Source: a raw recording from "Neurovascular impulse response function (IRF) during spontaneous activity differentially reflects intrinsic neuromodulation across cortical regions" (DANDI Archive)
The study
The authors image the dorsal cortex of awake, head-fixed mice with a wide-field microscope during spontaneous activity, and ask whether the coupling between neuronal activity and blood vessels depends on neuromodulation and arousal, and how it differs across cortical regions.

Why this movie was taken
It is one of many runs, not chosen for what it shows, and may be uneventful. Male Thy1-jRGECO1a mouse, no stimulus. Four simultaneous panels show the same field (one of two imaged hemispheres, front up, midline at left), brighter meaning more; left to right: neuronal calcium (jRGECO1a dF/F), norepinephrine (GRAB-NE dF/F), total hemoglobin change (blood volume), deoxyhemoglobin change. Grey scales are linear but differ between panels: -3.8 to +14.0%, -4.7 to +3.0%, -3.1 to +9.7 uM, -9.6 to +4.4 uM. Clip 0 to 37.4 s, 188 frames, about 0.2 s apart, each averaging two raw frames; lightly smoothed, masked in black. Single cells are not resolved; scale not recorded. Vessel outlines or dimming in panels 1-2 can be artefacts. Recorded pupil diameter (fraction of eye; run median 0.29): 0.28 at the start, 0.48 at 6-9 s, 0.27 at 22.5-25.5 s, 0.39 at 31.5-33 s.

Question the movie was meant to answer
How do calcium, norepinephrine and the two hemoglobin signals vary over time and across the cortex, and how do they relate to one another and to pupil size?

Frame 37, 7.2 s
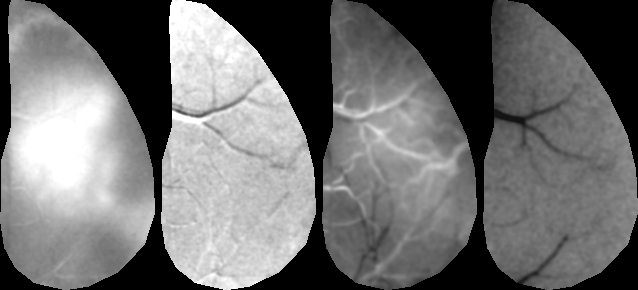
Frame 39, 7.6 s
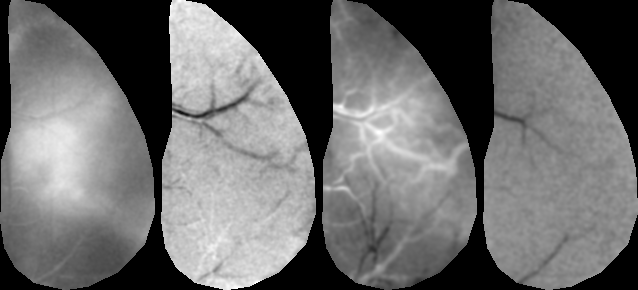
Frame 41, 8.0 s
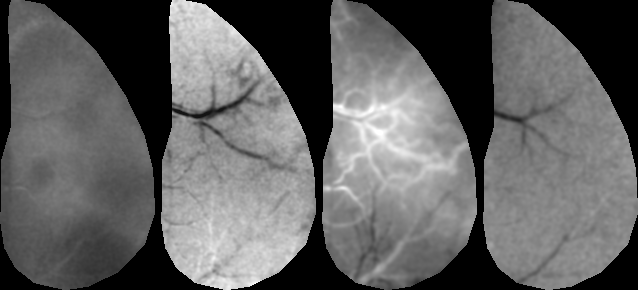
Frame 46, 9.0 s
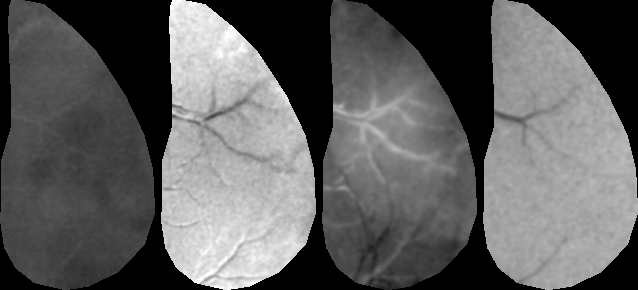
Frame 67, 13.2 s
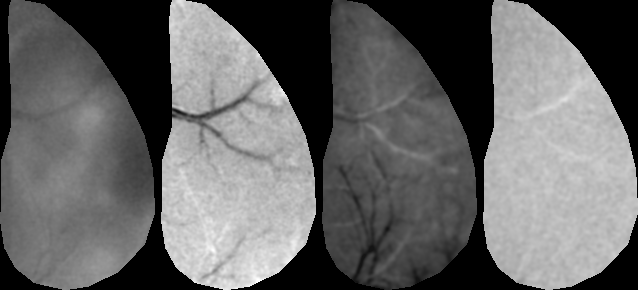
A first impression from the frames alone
The posterior arteriolar tree stays depleted in the high-norepinephrine hyperemia but fills in the later one. Seen: at 7.2-8.4 s the posterior tree is dark in total hemoglobin while central vessels are full. At 33.0-34.0 s central vessels are comparably or more full and the posterior tree is no longer dark. Posterior calcium is relatively low in both episodes (7.2-8.0 and 32.2-34.0 s). Inference: the posterior vessels may be more sensitive to constriction at high norepinephrine, so neuromodulation would change where blood goes and not only how much. The tree is also dark in quiet periods at lower norepinephrine, so norepinephrine cannot be its only cause.

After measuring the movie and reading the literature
The dark posterior tree is separate, possibly dural vessels
In one mouse, a branching set of vessels at the back of the field loses blood volume for tens of seconds after a strong arousal while the brain-surface arterioles beside it fill in both episodes, so the dark tree is mostly not the posterior arteriole bed; it may lie in the overlying membrane, which was not tested.

Tests that would settle this could not be run: no anatomy, depth or norepinephrine manipulation is available. So where the tree lies and why it changes are inferred.

The first reader saw a posterior tree dark in total hemoglobin at 7.2-8.4 s but not at 33-34 s, and proposed that posterior arterioles constrict more at high norepinephrine.

The brightness difference is real in this one clip: the tree is 1.38 uM below its flanks in the first window and 0.83 uM below in the second, beyond all 631 displaced masks, and also with a mask drawn from another recording. But only one branch nearly fills, and the tree was well filled at 4.4-5.4 s, inside the first episode.

The main correction is anatomical. Only 13-19% of the tree coincides with the arterioles that dilate; those form a tortuous network crossed by the straight dark branches. True posterior arterioles fill in 2 of 2 episodes, at 0.63 and 0.72 of central ones, and posterior parenchyma keeps about half of the central response (0.49, 0.54). There is little evidence of blood being redirected within cortex.

The tree has its own slow history: level with its flanks until 5 s, 1.5 uM low through 10-18 s, only partly recovered later. At matched surrounding volume the deficit goes from +0.2 to -1.3 uM. In 2 of 2 other clips of this mouse it also changes independently. In 2 of 3 other mice, a single vessel without an HbR change darkens, more weakly and at different delays; the third mouse was inconclusive. Across clips, loss followed 4 of 6 bursts. An earlier, longer estimate for rec_16124035 did not survive retracing and is withdrawn.

Dural vessels are the likeliest identity, since awake-mouse work shows most dural vessels constricting while pial vessels dilate and meningeal hemoglobin falling without overshoot. Against this, 30% of the tree overlies an HbR-visible vein, the tree brightens first, and timing varies. Lateral motion is unlikely; a small focus change is not excluded. Saturation could hide contrast at the first peak only.

Norepinephrine cannot be judged here: GRAB-NE correlates with local hemoglobin at -0.65 to -0.69, and this clip holds one slow arousal cycle. In this mouse the tree's sign agrees with a norepinephrine influence in 3 of 3 clips, so it remains possible. What is new is at most an example of a known kind of change recorded together with calcium and norepinephrine. The source paper was not obtainable; its record and abstract do not mention it.

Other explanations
1. First reader: posterior pial arterioles preferentially constricted by norepinephrine (about 8%). For: posterior GRAB-NE +0.46 vs -1.14%; right branch -0.72 vs -0.13; in rec_16124028 the tree is dark while GRAB-NE is high, and in rec_16124003 darkest when it is highest. Against: posterior arterioles fill in 2 of 2 episodes; the deficit outlasts NE and pupil. GRAB-NE correlates with local HbT at -0.65 to -0.69, so residual absorption confounds the contrast.
2. Lower posterior calcium alone (about 5%). Calcium-convolved fits: R2 0.84-0.85 for posterior parenchyma, at most 0.42 for the deficit; posterior calcium is lower at 33-34 s (0.68 vs 2.93%) while the tree is fuller.
3. Pial veins (about 20%). For: confluent shape, 30% overlap with an HbR-visible vein whose HbR rises. Against: the identified pial veins brighten in HbT at 10-18 s while the tree is dark; the 269 tree pixels away from HbR-visible veins show the deficit with little HbR change.
4. Motion, focus or processing (about 7%). No lateral shift: trunk at 38.8-39.1 px in four of five windows (37.6 at 4.4-5.4 s, when the trough is shallow and overlain by bright vessels), single trough without a bright flank. The central-vein centroid moves 115.9-117.3 px, but its sign also inverts. A small axial change between dura and brain is not excluded.
5. Slow NE/pupil integration by this tree: smoothed pupil plus flank HbT R2 0.87, frontal NE 0.82, but one slow cycle and lag chosen afterwards. Compatible with the main explanation.

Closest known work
Nearest opened: PMC4181491 (Gao & Drew abstract, opened): two-photon in awake mice, 29 dural vessels constricted during locomotion, 8 did not respond, 3 dilated, while all pial vessels dilated. Same: two vessel sets behaving oppositely. Differs: identified dural vessels, diameter, locomotion.
PMC11931294 (opened at passages): wide-field HbT in awake mice; meningeal HbT falls at locomotion onset without later overshoot; it cites long-lasting dural constriction. Same signal type; differs: locomotion-triggered, early onset, somatosensory window.
PMC4764666 (Gao & Drew 2016): not in the open collection, known only through PMC11931294.
Left as new: at most the same kind of change seen together with calcium and GRAB-NE during spontaneous activity, lasting tens of seconds in one clip.

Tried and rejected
Lagged correlation of the deficit with pupil, NE and calcium: pupil -0.77 at 8 s, one cycle only; zero-lag posterior NE -0.65, zero-lag calcium +0.62. First registration failed on a library argument; redone on HbR veins, r 0.98 and 0.93. Frames matched on flank HbT 1.2-2.6 uM: +0.22 at 0-3.6 s (11 frames), -1.29 at 6.6-9 s (7), -1.0 at 25-28 s (4), -0.92 at 30-35 s (8). The slow-step null was not used as a test because the mask was selected on that window; the beta map is partly circular. The late part of the rec_16124035 deficit was withdrawn after retracing.
Processing: the movies are changes from a baseline, so 'dark' means below that baseline or the flanks, not empty vessels. Smoothing (1.5 px), two-frame averaging and linear scaling act equally everywhere and cannot create a tree that changes over seconds; local saturation could compress contrast at 4.4-6 s, when the tree looked filled, but not at 7-18 s. The hemoglobin conversion may give wrong absolute uM for vessels above the brain. The 37 s excerpt was drawn from the half of the run with most pupil variation, so recovery and frequency cannot be judged.

